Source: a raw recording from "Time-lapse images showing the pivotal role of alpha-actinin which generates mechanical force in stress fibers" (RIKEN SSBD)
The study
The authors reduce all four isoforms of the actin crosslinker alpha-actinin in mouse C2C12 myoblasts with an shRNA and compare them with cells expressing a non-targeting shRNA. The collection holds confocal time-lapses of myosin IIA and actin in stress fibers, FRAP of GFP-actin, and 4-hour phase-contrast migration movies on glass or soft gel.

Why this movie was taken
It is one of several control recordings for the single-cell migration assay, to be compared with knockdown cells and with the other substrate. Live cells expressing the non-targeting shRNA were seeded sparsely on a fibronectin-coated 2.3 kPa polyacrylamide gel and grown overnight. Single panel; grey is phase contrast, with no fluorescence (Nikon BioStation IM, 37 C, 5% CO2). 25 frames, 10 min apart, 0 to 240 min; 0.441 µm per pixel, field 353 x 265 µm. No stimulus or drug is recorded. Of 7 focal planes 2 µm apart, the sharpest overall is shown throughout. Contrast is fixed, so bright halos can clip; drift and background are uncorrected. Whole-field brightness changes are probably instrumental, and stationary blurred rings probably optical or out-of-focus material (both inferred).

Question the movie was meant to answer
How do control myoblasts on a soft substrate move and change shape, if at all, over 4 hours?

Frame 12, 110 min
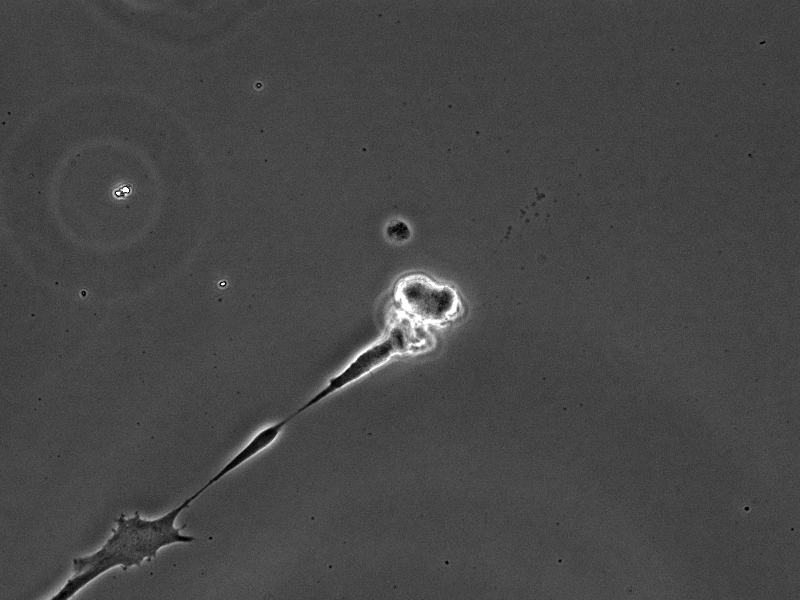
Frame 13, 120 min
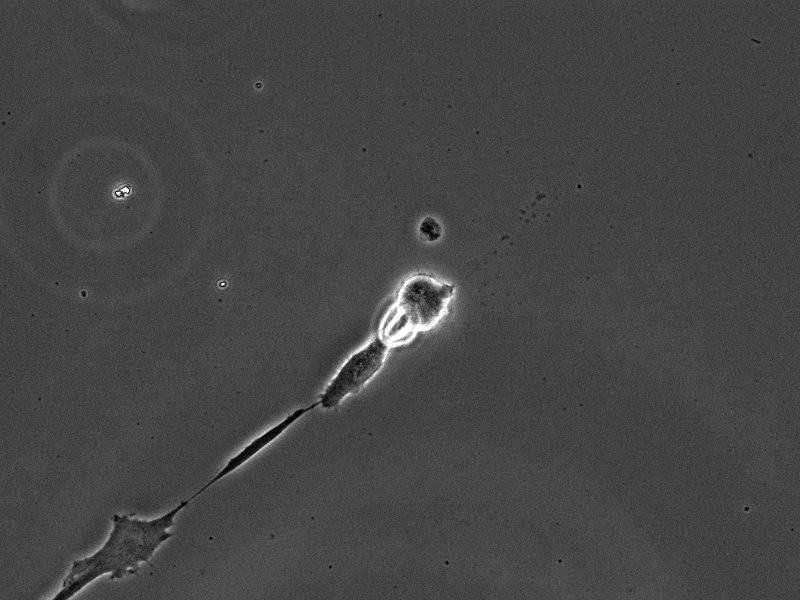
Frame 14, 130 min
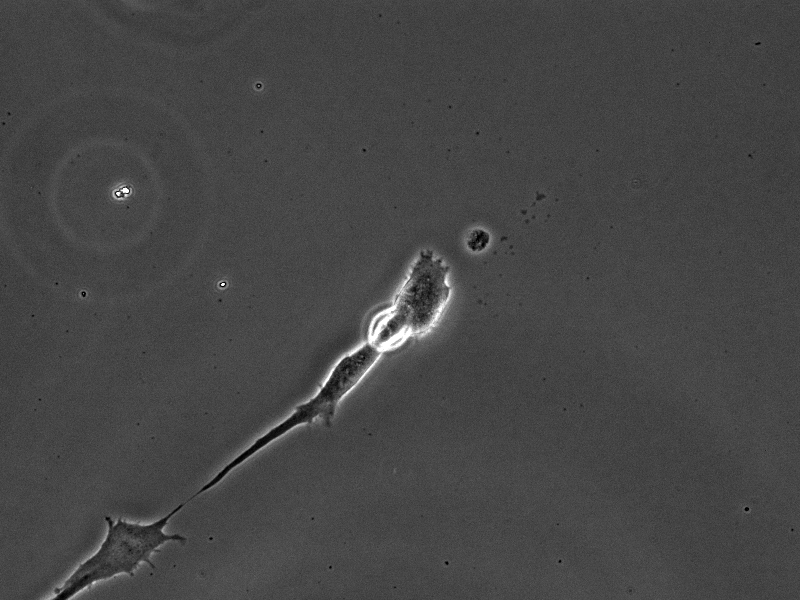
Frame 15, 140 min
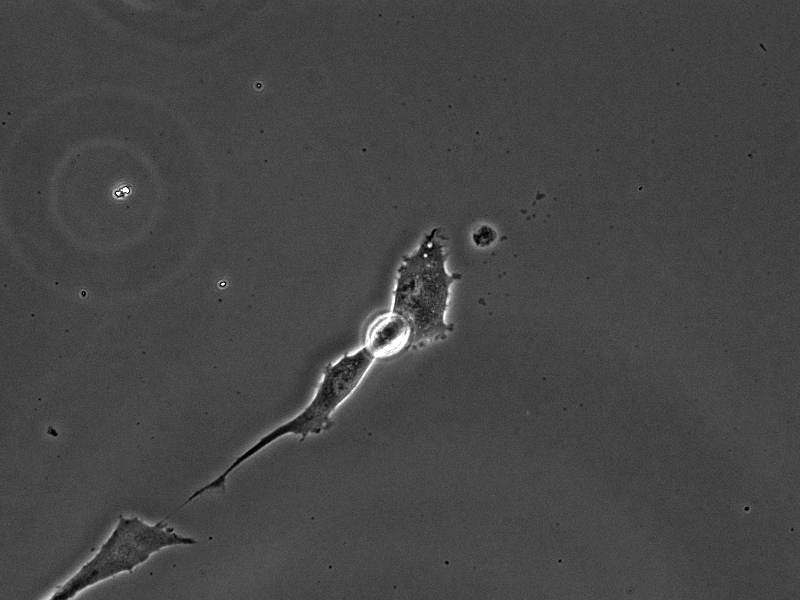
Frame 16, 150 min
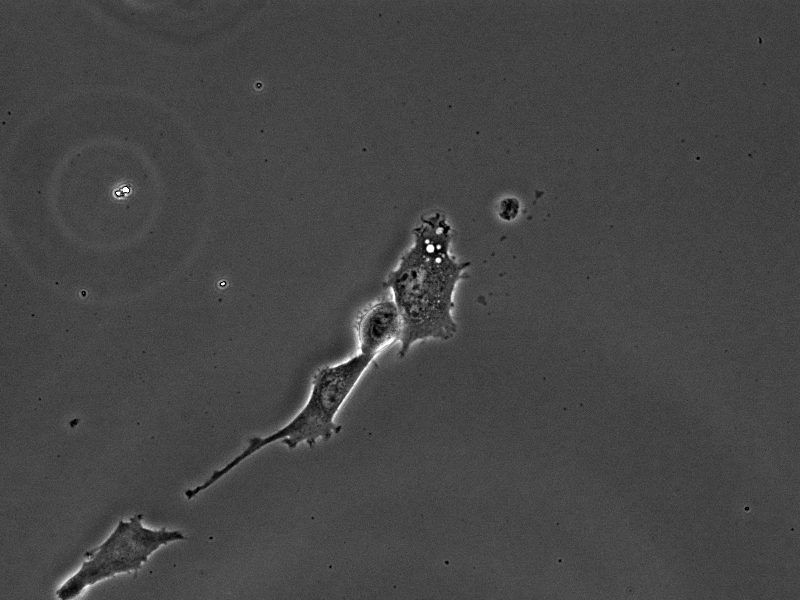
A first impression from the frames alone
One mother myoblast gives rise to three nucleus-containing territories, the middle one apparently binucleate. Seen: a single large nucleus with many nucleoli before 70 min. At 110 min there are two dark masses in a lobed body and a third dark bar at the tail base. By 160-180 min there are three domains with nucleolus-bearing nuclei: long and lobed in the body domain, apparently paired in the middle, and one small oval in the tail. Known: multipolar spindles, often in polyploid cells or cells with extra centrosomes, make three or more unequal products. Inference: this was a multipolar division of a large mother. It matters practically, because such a lineage would distort a single-cell migration track in a control dataset. Abscission is not resolved, so 'three nucleated territories' is firmer than 'three cells'.

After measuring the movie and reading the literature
One control muscle cell divides into three
In one recording, a large mouse muscle precursor cell rounded up and divided into three unequal nucleated bodies instead of two, the middle one with a double or deeply lobed nucleus; this looks like a rare but well-known kind of abnormal division.

What could not be tested comes first: there is no DNA, spindle or membrane label, no ploidy measurement, and one focal plane of seven. The claim therefore rests on shape and nucleoli in one event, 1 of 2 complete divisions in six movies.

A control myoblast on soft gel, with one nucleus carrying about seven or eight nucleoli, enters mitosis. Nuclear contrast breaks down at 70 min and the body rounds at 80-100 min, except for its long tail. The halo measure rises from 86-186 px to about 1400-2100 px, then falls; the same measure finds the division in knockdown movie 0207_11, and peaks at 865 px, from a thinning cell, in the other four.

At 110 min there are two dark masses in the upper lobe and a third at the tail base; nearby thick cytoplasm is equally dark, so they are not proven chromatin. By 120 min three bodies lie in a row, and by 150-160 min all three show nucleoli. Their nuclear areas at 240 min are about 399, 221 and 184 µm². The smallest matches an ordinary nucleus in another movie (190 µm²). The middle nucleus has two rounded units, either two nuclei or one constricted nucleus. A single plane with clipped halos could mislead at 80-140 min, but not create three nuclei that persist to 240 min.

The mother nucleus, 513 µm², is the largest of seven outlined. It exceeds the closest comparison, a knockdown cell about an hour before rounding, only 1.35-fold (1.0-1.8 with outline error), so polyploidy is about even odds. No second nucleated cell arrived. A far-tail fragment rejoins the tail daughter at about 180-190 min, without a visible nucleus. In 0207_11 a tailed cell made two nucleated daughters and an enucleate-looking fragment, so a retained tail alone does not make a third nucleus.

I conclude that one mother gave three nucleated bodies in one mitosis (0.93), most likely by a multipolar, simplest tripolar, division (0.82). Spindle polarity, ploidy, cause and final abscission are untested; edges become separate but contacts persist. A bipolar spindle with a third nucleus from lagging chromosomes is the main rival (0.11).

The record does not mention division, and the likely source paper could not be opened. The nearest paper read reports spontaneous tripolar mitosis in about 1-2% of MCF10A cells, with cytokinesis failure giving polyploid progeny. A one-to-four division with a dinucleate daughter is also published. What remains new is one more example in a myoblast line. It supports no rate and no link to gel or alpha-actinin; it warns that this control migration track is interrupted by an abnormal division from about 80 min.

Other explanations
1. Bipolar spindle, with a lagging chromosome group or nuclear fragmentation supplying a third nucleus and an extra furrow (0.11). For: no spindle seen; the middle nucleus is lobed. Against: the three nuclei form together in separate bodies and the smallest is 184 µm², too large for a usual micronucleus.
2. A second cell present or arriving (0.02). Against: one nucleus in the field before rounding (supplied panels); the round debris stays outside; the rejoining tail fragment shows no nucleus.
3. A tail fragment misread as a nucleated cell (0.02). For: 0207_11 makes such a fragment. Against: the tail daughter here has an oval nucleus with nucleoli.
4. Four chromosome groups in three bodies, by partial furrowing or rapid re-fusion: a variant of multipolar division, not excluded (see novel case).
5. Processing artefact (<0.01): one original frame per time point, no projection or averaging across time; debris and fixed particles run continuously through the sequence. Showing one focal plane of seven, with clipped halos, could hide or mimic a dark mass in frames 9-15, but cannot create three nuclei with nucleoli persisting over frames 17-25.

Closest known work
Nearest: PMC13325660 (passages read): spontaneous tripolar mitosis in about 1-2% of MCF10A cells without drug or genetic perturbation; cells viable; polyploid progeny attributed to cytokinesis failure during or after tripolar mitosis. Same: spontaneous three-way division, chromosome sets possibly sharing a cell. Differs: human breast epithelium, DNA dye, sequencing. Left as new: only one more example, in C2C12 myoblasts on soft gel, without DNA evidence.
PMC4773363 (opened): incidental one-to-four division in SW1736 thyroid carcinoma; one daughter became dinucleate. Same: accidental recording, 10 min interval. Differs: four daughters, H2B label, cancer cell.
PMC3208627 (passages read): multipolar, including tripolar, mitosis of tetraploid human and mouse cells, dependent on p53. Differs: induced tetraploidy, not myoblasts.
PMC6721694 (passages read): polyploid cancer cells dividing into three or more, with and without heat shock.
PMC7281535 (passages read): immortalised human myoblast fusion hybrids; discusses tetraploidy, extra centrosomes and multipolar mitosis; no such live division in the passages read.
PMC3248137 (opened, no match for tripolar or binucleate; abstract): multipolar mitosis in tetraploid mouse fibroblasts.

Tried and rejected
Bright-halo detector on 6 movies: finds both known divisions and no other rounding; 0204_9 rises to 865 px from a thinning cell. Other movies were viewed at every second frame, so the detector covers the gaps. Daughter nuclei in 0207_11 could not be outlined, so there is no bipolar daughter/mother area control; first coordinates for them missed the cells. Matching each dark mass of frame 12 to a daughter failed at 10 min and one plane. Polyploidy from nuclear area: not decisive (1.35-fold, range 1.0-1.8), so its probability was lowered to 0.5. Two searches did not surface a C2C12 live three-way division, which does not prove absence.

